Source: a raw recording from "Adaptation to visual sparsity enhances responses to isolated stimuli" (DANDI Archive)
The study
The authors image genetically targeted motion-vision neurons in the optic lobe of living, head-fixed Drosophila by two-photon microscopy while the fly views light and dark patterns, and ask how these neurons adapt to stimulus sparsity, that is, whether contrast changes are rare and isolated or dense.

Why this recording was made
It is one of many covering several ON- and OFF-pathway cell types, and was not chosen for what it shows. Mi1 neurons (ON-pathway medulla cells) express GCaMP6f (brighter = more calcium) in a female, 2-7 days old (+;UASGC6f;R19F01). Top: fluorescence in one optical plane, background-subtracted, fixed contrast, gamma 0.8. Bottom: change from each pixel's clip median (grey none, white brighter, black dimmer), more heavily smoothed. The clip is the first minute of 7 min: 195 frames, each averaging 4 raw frames, about 0.31 s apart at the stated 13 frames/s (the file also carries a conflicting rate of 3). Faster changes are blurred. Stimulus identity and times, and scale, are not recorded; orientation may be rotated or mirrored. Speckle is photon noise; paired black and white edges may be tissue motion; faint stripes may be stray stimulus light. No motion or bleaching correction was added to the authors' own alignment.

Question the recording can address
Does Mi1 calcium signal change during this minute, and if so where and when?

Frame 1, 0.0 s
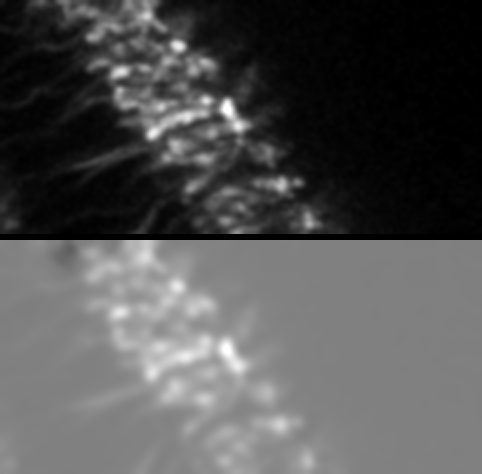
Mi1 neurons are columnar cells of the fly's medulla, roughly one per column, so side by side they form a map of visual space. From other work, light increments reach them mainly through L1: L1 releases less glutamate, which lifts inhibition from Mi1. Mi1 then depolarises, calcium enters its terminals, and it releases acetylcholine onto T4 dendrites, the first direction-selective cells of the ON pathway. GCaMP6f follows that calcium, slowly enough that it smooths rapid events. The study asks whether these responses rescale when contrast changes are rare rather than dense.

Here the Mi1 arbors form an oblique band of bright varicosities, where synapses probably cluster. Thin, roughly parallel neurites enter it from one side, as expected for processes linking medulla layers. The band could be the proximal layer, M9–10, but the frame alone cannot settle that.

The population begins with raised calcium: nearly the whole band lies above its own clip median, as do some of the neurites, most strongly in a few varicosities along the far edge and one elongated process. Such a broad elevation fits a shared response to light at the start of recording, including scan or screen onset, but later bleaching or focus drift would also make the first frame look high.

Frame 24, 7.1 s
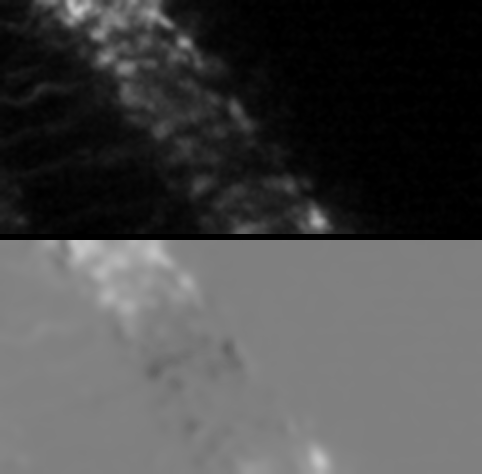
The Mi1 population lets its first calcium rise peak and decay, then responds again, first as a whole and afterwards in separate patches. The first rise peaks at 0.3 s, about 3.6 times the band's clip median, and is gone by 1.2 s; the arbors stay below their medians from 1.5 to 3.7 s. At 4.0–4.3 s the whole band, with its neurites, jumps to about 2.5 times median, every stretch peaking in the same 0.31 s step. Faint stray screen light first reaches the dark tissue at 4.0 s, so this is most simply a shared ON response as the display lights up. The earlier rise came before that light, so the start of laser scanning is its likelier trigger. The second rise also argues against bleaching as the cause of the high start.

All arbors are low again by 5.2 s. At 5.5–6.2 s a mid-band group brightens anew, at 6.5–6.8 s a small cluster at one end, and at 7.1 s the opposite end of the band while the mid-band is dim. Because neighbouring columns view neighbouring points, this suggests local light increments, though the stimulus is unrecorded. The quick falls probably combine transient Mi1 responses, calcium clearance and GCaMP6f decay. A small tissue shift at 7.1 s could account for some fine dark spots, but not for the broad patch.

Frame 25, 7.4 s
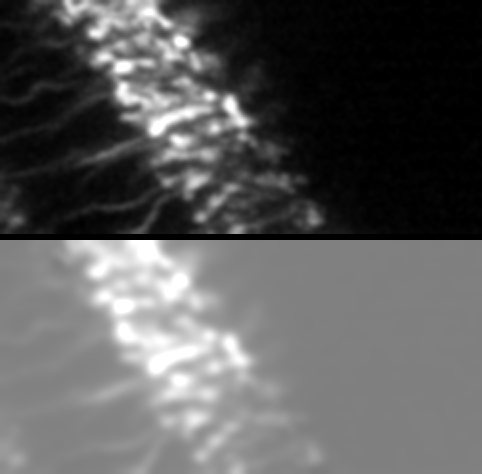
Mi1 neurons across most of the band now take up calcium together, within one 0.31 s step. The mid-band arbors change most: a long terminal whose near end lay below its median at 7.1 s becomes one of the brightest structures. The neurites entering beside it also brighten, so the rise includes the axons as well as the synaptic swellings. Depolarisation probably spreads passively along each axon and opens voltage-gated calcium channels, most densely at the terminals.

Such synchrony suggests a light increment covering many columns, though the stimulus is unrecorded. The response is uneven. The end of the band already raised at 7.1 s climbs further, while the small cluster at the opposite end falls and its neighbours rise only modestly. Those columns may have seen less light or be decaying from their earlier response. The tissue shifts slightly, which could sharpen some processes but hardly explains brightening across so many arbors.

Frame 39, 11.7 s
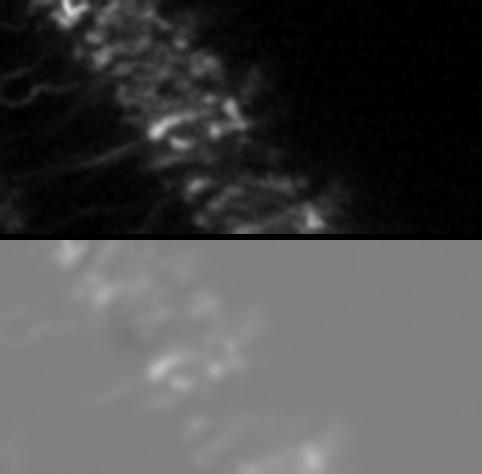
The Mi1 population finishes the band-wide response in sequence and then fails to return to rest. I took the rise at 7.4 s as shared, but the bright-varicosity end led at 7.1 s, the mid-band rose at 7.4 s, and the arbors at the opposite end peak only at 7.7 s, at about four times their median. This order fits a light edge passing over neighbouring columns in about 0.6 s, though the stimulus is unrecorded. The mid-band then peaks again at 8.3 s, so it must have received renewed drive.

From 8.9 s small groups of columns follow separate time courses on a raised background. The long mid-band terminal and its entering neurite stay near twice their medians until 11.1 s. The small cluster at the opposite end climbs again to 9.2 s as the others fall. A patch beside the mid-band group peaks at 9.8 s and is largely gone by 10.5 s, and the bright-varicosity end rises at 10.8 s.

The band as a whole still stands about 1.3–1.6 times its median at 11–11.7 s. GCaMP6f decay cannot hold a signal up for seconds, so continued or repeated light increments are likelier, perhaps with slow adaptation to a changed stimulus. Some frames are blurred by motion, but the patches span whole arbors.

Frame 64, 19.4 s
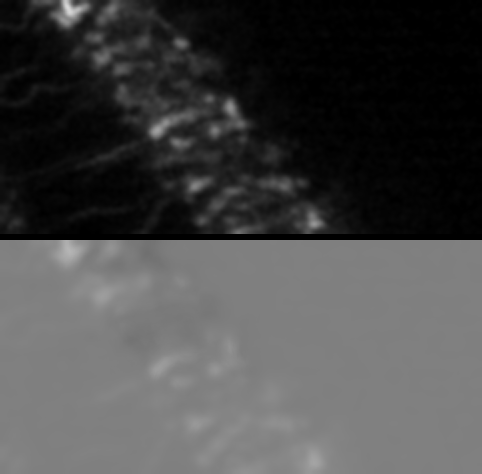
Mi1 neurons give another strong band-wide response on top of the raised background, and only then settle toward baseline. The opposite end leads at 12.9 s, the mid-band and its neighbours on that side peak at 13.2 s, and the arbors at the bright-varicosity end peak at 13.5 s, when the band reaches about three times its median. The neurites switch in the same order: one entering near the opposite end is brightest at 13.2 s, one beside the bright-varicosity end at 13.5 s. This is the reverse of the order at 7.1–7.7 s. A light edge crossing the columns in about 0.6 s fits it, though the stimulus is unrecorded.

The wave has faded by 14.2 s, but the long terminal, the arbors near the bright-varicosity end and the opposite end stay raised. A weaker rise follows at 15.4–16.3 s, in arbors at both ends and at the far edge. Most arbors approach their medians at 16.9 s, so the raised state that began at 7.4 s has lasted about nine seconds; denser drive at this stage or slow adaptation could explain it.

At 18.2 s the tissue moves by several varicosity widths, leaving paired edges, so the very bright end varicosities cannot be read as calcium entry. By 19.4 s it has resettled and only modest elevations remain.

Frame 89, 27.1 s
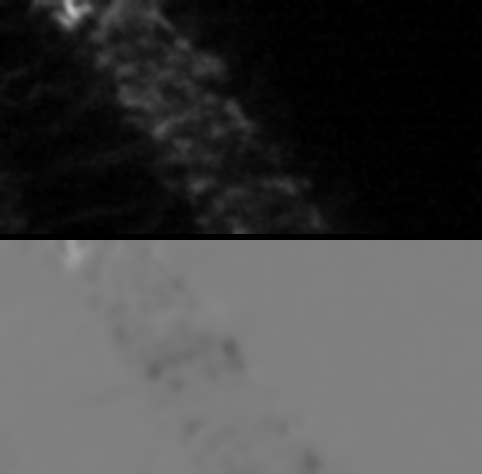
Mi1 neurons give two band-wide waves of calcium that run in opposite directions, with a quiet phase between them. At 19.7 s arbors near the bright-varicosity end start to rise. They and the mid-band peak at 20.0 s, and the opposite end peaks at 20.3 s, staying high to 20.6 s as the rest fades. By 21.5–21.8 s nearly the whole band is well below median. Small rises follow at the opposite end at 22.8 and 24.3 s while the mid-band stays low.

The next wave starts at that opposite end at 25.2 s. Its arbors and a neurite entering there peak at 25.5 s, at about three times their medians. The mid-band and the arbors beyond it peak at 25.8 s, and the bright-varicosity end stays high at 26.2 s when the opposite end is already back at median. The whole band takes part, though at any one moment only some of it is bright.

The waves follow those at 7.1 and 12.9 s at roughly six-second intervals and keep alternating in direction. A light edge sweeping back and forth is the simplest drive, though the stimulus is unrecorded. By 27.1 s most arbors are below median, fitting a transient ON response with fast calcium clearance, perhaps helped by renewed inhibition at light offset. The still-raised end varicosities may partly reflect tissue motion.

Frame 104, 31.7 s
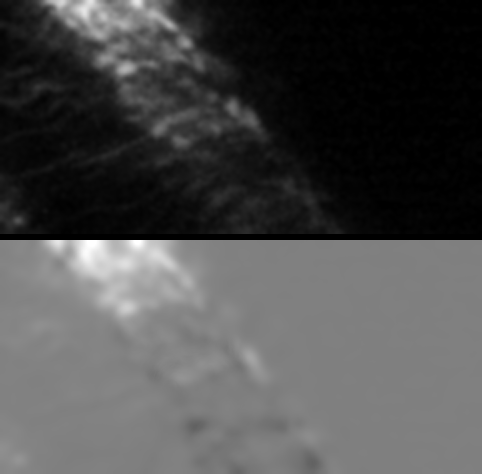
Mi1 neurons in a narrow group of mid-band columns give a brief, strong calcium response, and within about 3 s the high signal moves to one end of the map. The whole band is at or below median at 27.7 s. By 28.6 s the long terminal, its neighbours on one side and the far-edge varicosity are very bright, with a neurite entering alongside. Arbors just beyond the long terminal stay dim, while a small cluster at the opposite end rises too. Such sharp borders suit separate columns seeing separate local light increments, though the stimulus is unrecorded. Most of the signal is gone by 29.5 s. The long terminal and far-edge varicosity fade more slowly, and by 30.8 s most arbors dip below median.

At 31.7 s many arbors at the bright-varicosity end are high together. Calcium entry probably contributes, but the tissue has also moved: the far-edge varicosity is displaced and arbors at the opposite end lose their familiar shapes, so brighter arbors may have entered the plane.

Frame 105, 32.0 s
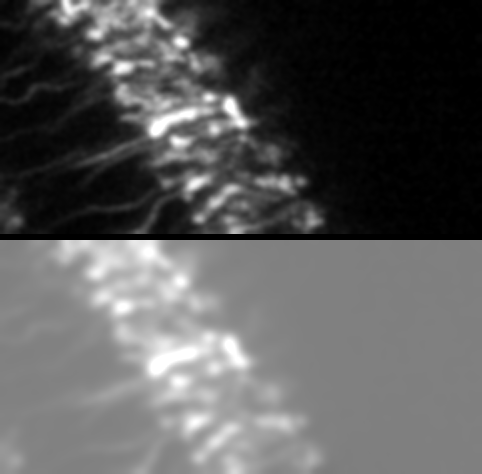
Mi1 neurons across the whole imaged band now hold raised calcium together, about six seconds after the previous band-wide response. The arbors have regained their familiar shapes, so the tissue has moved back into plane, and refocusing accounts for part of the jump since 31.7 s. It cannot account for all of it, because nearly every arbor lies well above a median set mostly by in-plane frames, and the band as a whole reaches about three times that median.

The bright-varicosity end was already two to three times its median at 31.7 s, with a neurite beside it, and stays high. The long mid-band terminal and far-edge varicosity, near their medians a step earlier, are now among the strongest, as at 28.6 s. The arbors beyond them that stayed dim then are raised too, with several entering neurites, while the outermost arbors at the opposite end are still climbing. So the rise appears to travel away from the bright-varicosity end, as at 19.7–20.6 s and opposite to 25.2–26.2 s. An edge of light crossing neighbouring columns is the simplest drive, though the stimulus is unrecorded and the displaced tissue could have hidden some of the mid-band's onset.

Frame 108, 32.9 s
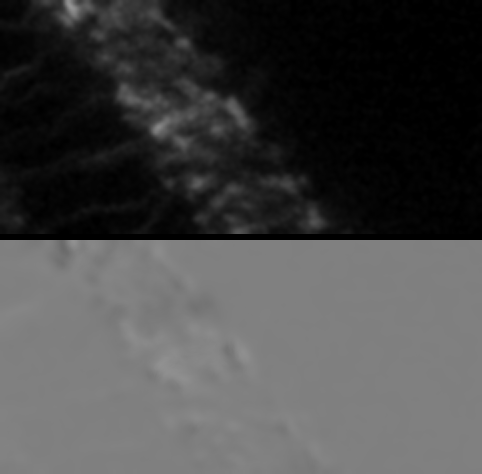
Mi1 neurons pass the band-wide response on to the opposite end and finish it within about 0.9 s, a much cleaner recovery than the one after 7.4 s, which left the band raised for seconds. The outermost arbors at the opposite end nearly double between 32.0 and 32.3 s, reaching about 3.5 times their median, just as the arbors at the bright-varicosity end and the mid-band fall and the neurites entering the mid-band dim by about half. Calcium is therefore dropping in the cells that responded first while the last cells reach their peak. From the bright-varicosity end to the opposite end the response takes about 0.6 s, as expected if a light edge crossed the columns in that order, though the stimulus is unrecorded.

The long terminal and far-edge varicosity fade more slowly than the arbors beside them, still above median at 32.6 s with their shapes intact, so defocus is not the main cause of the dimming. By 32.9 s nearly every arbor is close to its median. Calcium entry had probably stopped or fallen sharply, leaving clearance and GCaMP6f decay to set the pace. Small motion edges at 32.9 s blur the final few differences.

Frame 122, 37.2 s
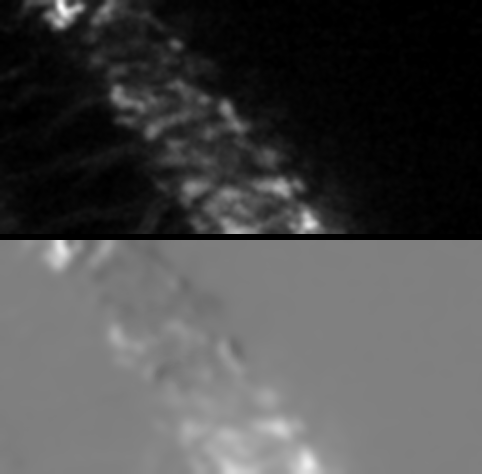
Mi1 neurons rest near or below their medians until 34.5 s, then one narrow mid-band site responds twice before activity appears at the opposite end of the map. At 35.1 s the far-edge varicosity and long terminal brighten while a patch beside them dips. Both are dim again by 35.7 s and bright by 36.6 s. Because they line up across the band and rise and fall together, they may belong to one Mi1 cell or column, driven by two brief local light increments.

This fall within 0.6 s weakens my earlier suggestion that slow clearance makes these structures outlast their neighbours; prolonged drive now seems likelier, although these peaks are smaller.

By 37.2 s the pair has weakened, while arbors throughout the opposite end, at or below median at 36.6 s, have taken up calcium. Tissue movement leaves paired edges at the far-edge varicosity and clouds the rise in the very bright end varicosities, but hardly explains brightening across so many whole arbors.

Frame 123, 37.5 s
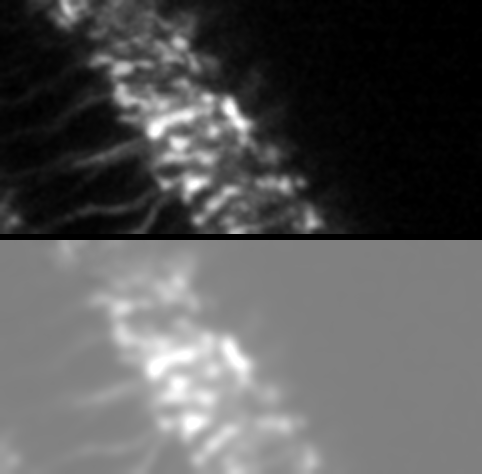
Mi1 neurons across nearly the whole band now take up calcium, as a wave that began at the opposite end at 37.2 s reaches the mid-band. The rise is steepest there: the long terminal and far-edge varicosity, near their medians a step ago, reach about 3.5 times median, with neighbouring terminals and several entering neurites. Neurites and synaptic swellings rising together fit depolarisation of whole cells.

The outermost arbors at the opposite end have already weakened, while those just inside them are still climbing and the arbors near the bright-varicosity end are only partly up. The very bright end varicosities themselves have not yet joined; their modest elevation since 36.6 s may be partly tissue movement. This staggered order repeats the direction of 25.2–26.2 s and reverses that of 31.7–32.3 s, so an edge of light sweeping over neighbouring columns remains the simplest drive, though the stimulus is unrecorded.

The tissue also sharpens as it settles, which contributes to the contrast but cannot explain so many intact arbors rising in order. Small shifts like this occur throughout the recording and are no larger before band-wide rises than at other times, so they give no reason to link the response to the fly's own movement.

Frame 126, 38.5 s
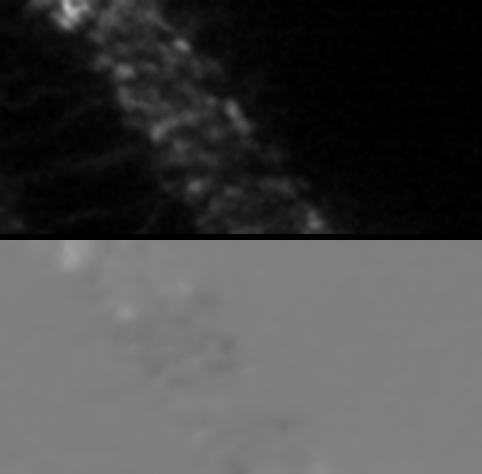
Mi1 neurons complete the wave: the opposite end led at 37.2 s, the mid-band peaked at 37.5 s, and the bright-varicosity end peaks at 37.8 s, just as the mid-band falls and the outermost opposite arbors near their median. Successive drive fits best, such as a bright edge or bar crossing neighbouring columns' receptive fields in about 0.6 s, though the stimulus is unrecorded. The order is the same as at 12.9–13.5 and 25.2–26.2 s and the reverse of 19.7–20.6 and 31.7–32.3 s, so the map is now being crossed alternately in each direction about every six seconds. Such regularity is hard to explain by unrelated local increments.

The neurites entering near the opposite end dim with their arbors, as expected if whole cells repolarise. By 38.2 s the bright-varicosity end is also falling, and by 38.5 s most arbors are at or slightly below median, consistent with transient input and rapid calcium clearance. Only the very bright end varicosities and a nearby arbor remain modestly raised. Slight movement and blur affect the faintest differences.

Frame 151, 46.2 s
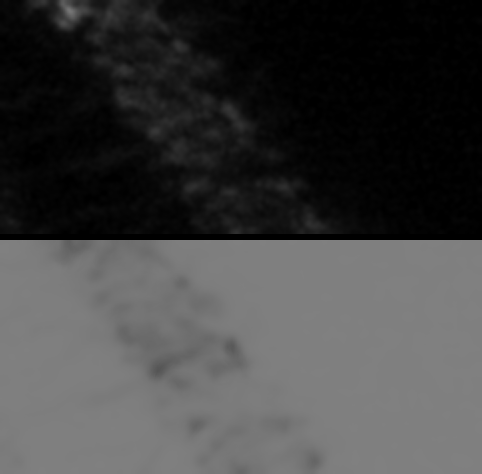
Mi1 neurons respond in changing local groups, give another band-wide wave, and then fall to one of their lowest levels. At 39.4–40.0 s arbors between the bright-varicosity end and the mid-band rise to two to two and a half times median, with a smaller cluster toward the opposite end. By 40.9 s that cluster has faded and the long terminal has brightened a little, and the entering neurites switch likewise. At 42.5 s arbors from the bright-varicosity end to mid-band are modestly raised together. These patches fit separate local light increments, though the stimulus is unrecorded.

The main event follows. Arbors at the bright-varicosity end rise at 44.0 s, nearly the whole band with several neurites is high at 44.3 s, about 2.5 times median, and the outermost opposite arbors peak at 44.6 s. This order reverses 37.2–37.8 s and keeps the six-second alternation, as expected for an edge of light crossing back over the columns.

By 45.2 s most arbors are below median, and at 46.2 s nearly all are at about half of it, with the neurites almost invisible. A similar trough followed the waves at 20.0 and 25.8 s, so the low calcium is probably real: darkening raises L1 glutamate release and inhibits Mi1. Blur at 46.2 s shows that defocus or movement contributes.

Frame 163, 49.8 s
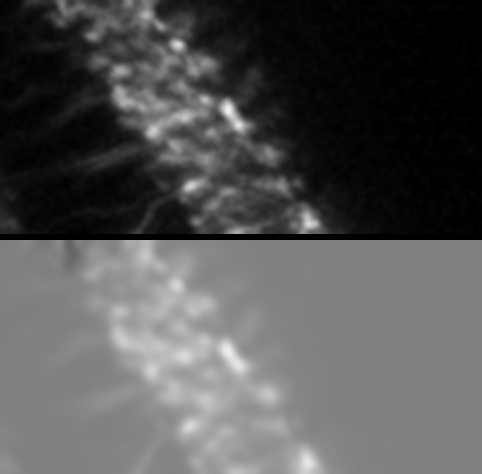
Mi1 neurons leave their low state one local group at a time, then begin the next band-wide wave. At 46.8 s the arbors are sharper, yet the mid-band and opposite end remain below median, so low calcium, not just defocus, contributed to the dim map at 46.2 s.

At 47.1–47.4 s the arbors between the bright-varicosity end and the mid-band are strongly raised while their neighbours stay low. They fade by 47.7–48.0 s, and at 48.3–48.6 s the long terminal and far-edge varicosity brighten together, again as if they belong to one cell or column. Both are below median at 49.2 s, fitting brief local light increments and quick recovery.

At 49.5 s the outermost arbors at the opposite end rise to about two and a half times median while the mid-band is still low, and by 49.8 s the mid-band and several neurites have joined. The direction is again that of 37.2–37.8 s, about twelve seconds earlier, as an edge sweeping back and forth would give, though the stimulus is unrecorded. A separate group between the bright-varicosity end and the mid-band had also risen by 49.5 s, so a local response probably overlaps the wave. Movement alters the very bright end varicosities, so their dimming is not interpretable.

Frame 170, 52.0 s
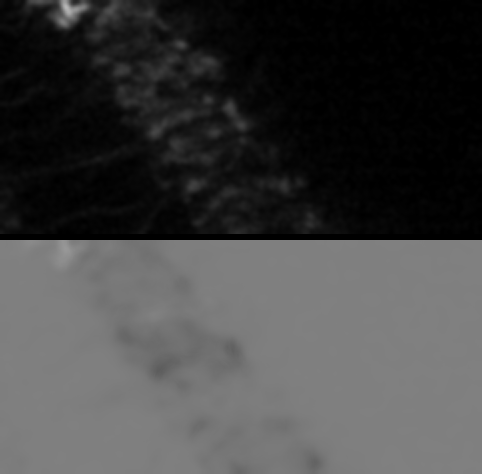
Mi1 neurons complete the band-wide wave along the map, then stay quiet for about a second. The opposite end is already weakening at 50.2 s, while arbors from the mid-band to the bright-varicosity end climb to one of the strongest peaks of the recording so far, four to five times median in places, and several entering neurites brighten. By 50.5 s the opposite end is near its median but the other half is still high. The sweep runs in the same direction as at 25.2–26.2 and 37.2–37.8 s, as an edge crossing the columns would give, though the stimulus is unrecorded. Its size shows no sign that the repeated sweeps are wearing the Mi1 response down.

By 51.1 s only a faint patch between the bright-varicosity end and the mid-band is still raised, so calcium clears quickly even after a large rise. The long terminal and far-edge varicosity do not outlast their neighbours this time, further evidence that prolonged input explained their earlier persistence. They dip most through 52.0 s, perhaps from inhibition during darkness, or because frequent responses raised their medians.

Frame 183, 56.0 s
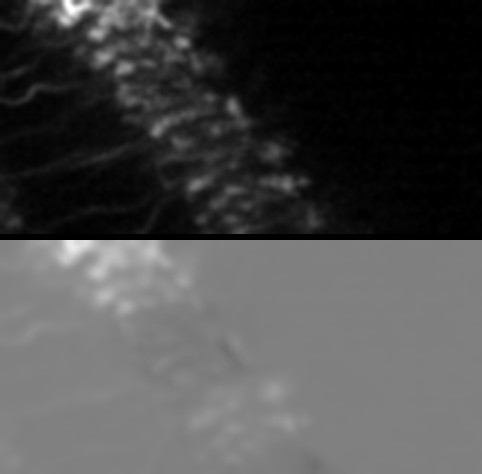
Mi1 neurons leave the quiet phase through local responses that run twice in the same order, before any band-wide rise. At 52.6 s only a faint rise marks the bright-varicosity end. By 53.2 s two arbor groups between there and the mid-band are strongly raised, separated by a gap, and a neurite leading to the inner group brightens with it. A cluster beyond the mid-band peaks at 53.5–53.8 s as they fall, and is itself fading by 54.2 s. The inner group rises again at 54.8–55.1 s, part of it more weakly than before, and the cluster follows at 55.4–55.7 s. The mid-band between them changes much less, so this is not a wave filling the whole band. Paired local light increments, or small bright features passing over some columns and sparing others, fit better, though the stimulus is unrecorded. The weaker repeat could reflect adaptation, but equally smaller contrast.

The far-edge varicosity peaks at 55.4 s while the long terminal's near end weakens, so my suggestion that they belong to one cell now looks doubtful.

By 56.0 s arbors at the bright-varicosity end and neurites beside them are raised. Slight movement leaves edges at the far-edge varicosity.

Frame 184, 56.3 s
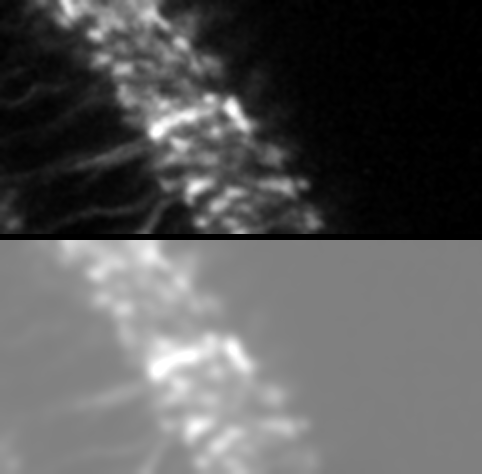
Mi1 neurons across the imaged band now share another calcium rise, about six seconds after the last, with the mid-band following the bright-varicosity end. At 56.0 s the bright-varicosity end was already high, about twice its median, and the opposite end modestly raised by its own local response, while the mid-band lay near its median. Within 0.31 s the long terminal and far-edge varicosity become among the brightest structures, and arbors at the opposite end climb too.

The neurites switch with them: those beside the bright-varicosity end dim as those entering the mid-band and opposite end brighten, so calcium is probably falling in the first cells while later ones depolarise. This fits a bright edge crossing the map from the bright-varicosity end, opposite to 49.5–50.2 s and in the direction of 31.7–32.3 and 44.0–44.6 s. Each of those began about twelve seconds after the one before it in the same direction, and this rise keeps that rhythm, which separate unrelated increments would hardly do. The stimulus itself is unrecorded. Arbors keep their positions, so movement hardly explains the rise.

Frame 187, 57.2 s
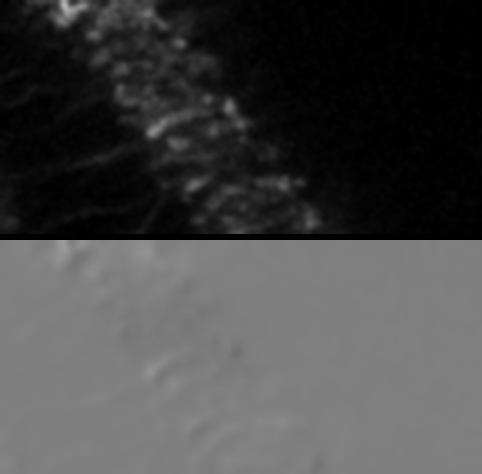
Mi1 neurons finish the band-wide response in sequence, as calcium peaks at the bright-varicosity end at 56.0–56.3 s, mid-band at 56.3 s and the outermost opposite end at 56.6 s. At 56.6 s those outermost arbors more than double, to about 3.6 times their median, while the long terminal and its entering neurite are already fading. The same late arrival was seen at 20.3, 32.3 and 44.6 s, so a bright edge crossing neighbouring columns in about 0.6 s accounts for all four, though the stimulus is unrecorded.

Comparable responses in either order are expected of Mi1, which is not itself direction-selective; from other work, T4 extracts direction by combining inputs from neighbouring columns.

Most of the signal is lost by 56.9 s, when blur contributes, but arbors sharp again at 57.2 s sit near their medians, so calcium has really fallen. Edges at the very bright end varicosities probably reflect movement.

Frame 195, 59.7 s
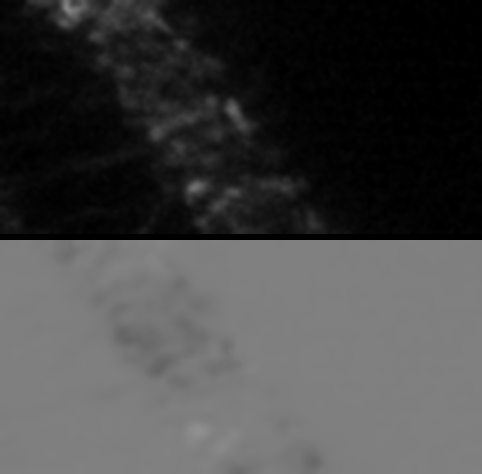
Mi1 neurons end the minute with local rather than band-wide responses. At 57.5 s the mid-band is below median, although blur contributes, and by 58.2 s its arbors have recovered to slightly above it. At 58.5 s a cluster toward the opposite end takes up calcium, most strongly near the far edge. By 58.8 s it spans the band's depth, and the long terminal and far-edge varicosity are high too, while arbors between the two groups and the outermost ones stay low. This fits separate local light increments better than a sweep, though the stimulus is unrecorded.

Within the cluster, the far-edge part fades first, while the entry-side swelling stays raised to 59.7 s. Its neurite is clear at 58.8 and 59.4 s, so the two parts may be different cells.

By 59.7 s most arbors are below median, partly through blur. Mi1 calcium clearly changes throughout this minute, both locally and across the band, but adaptation cannot be judged without stimulus times.

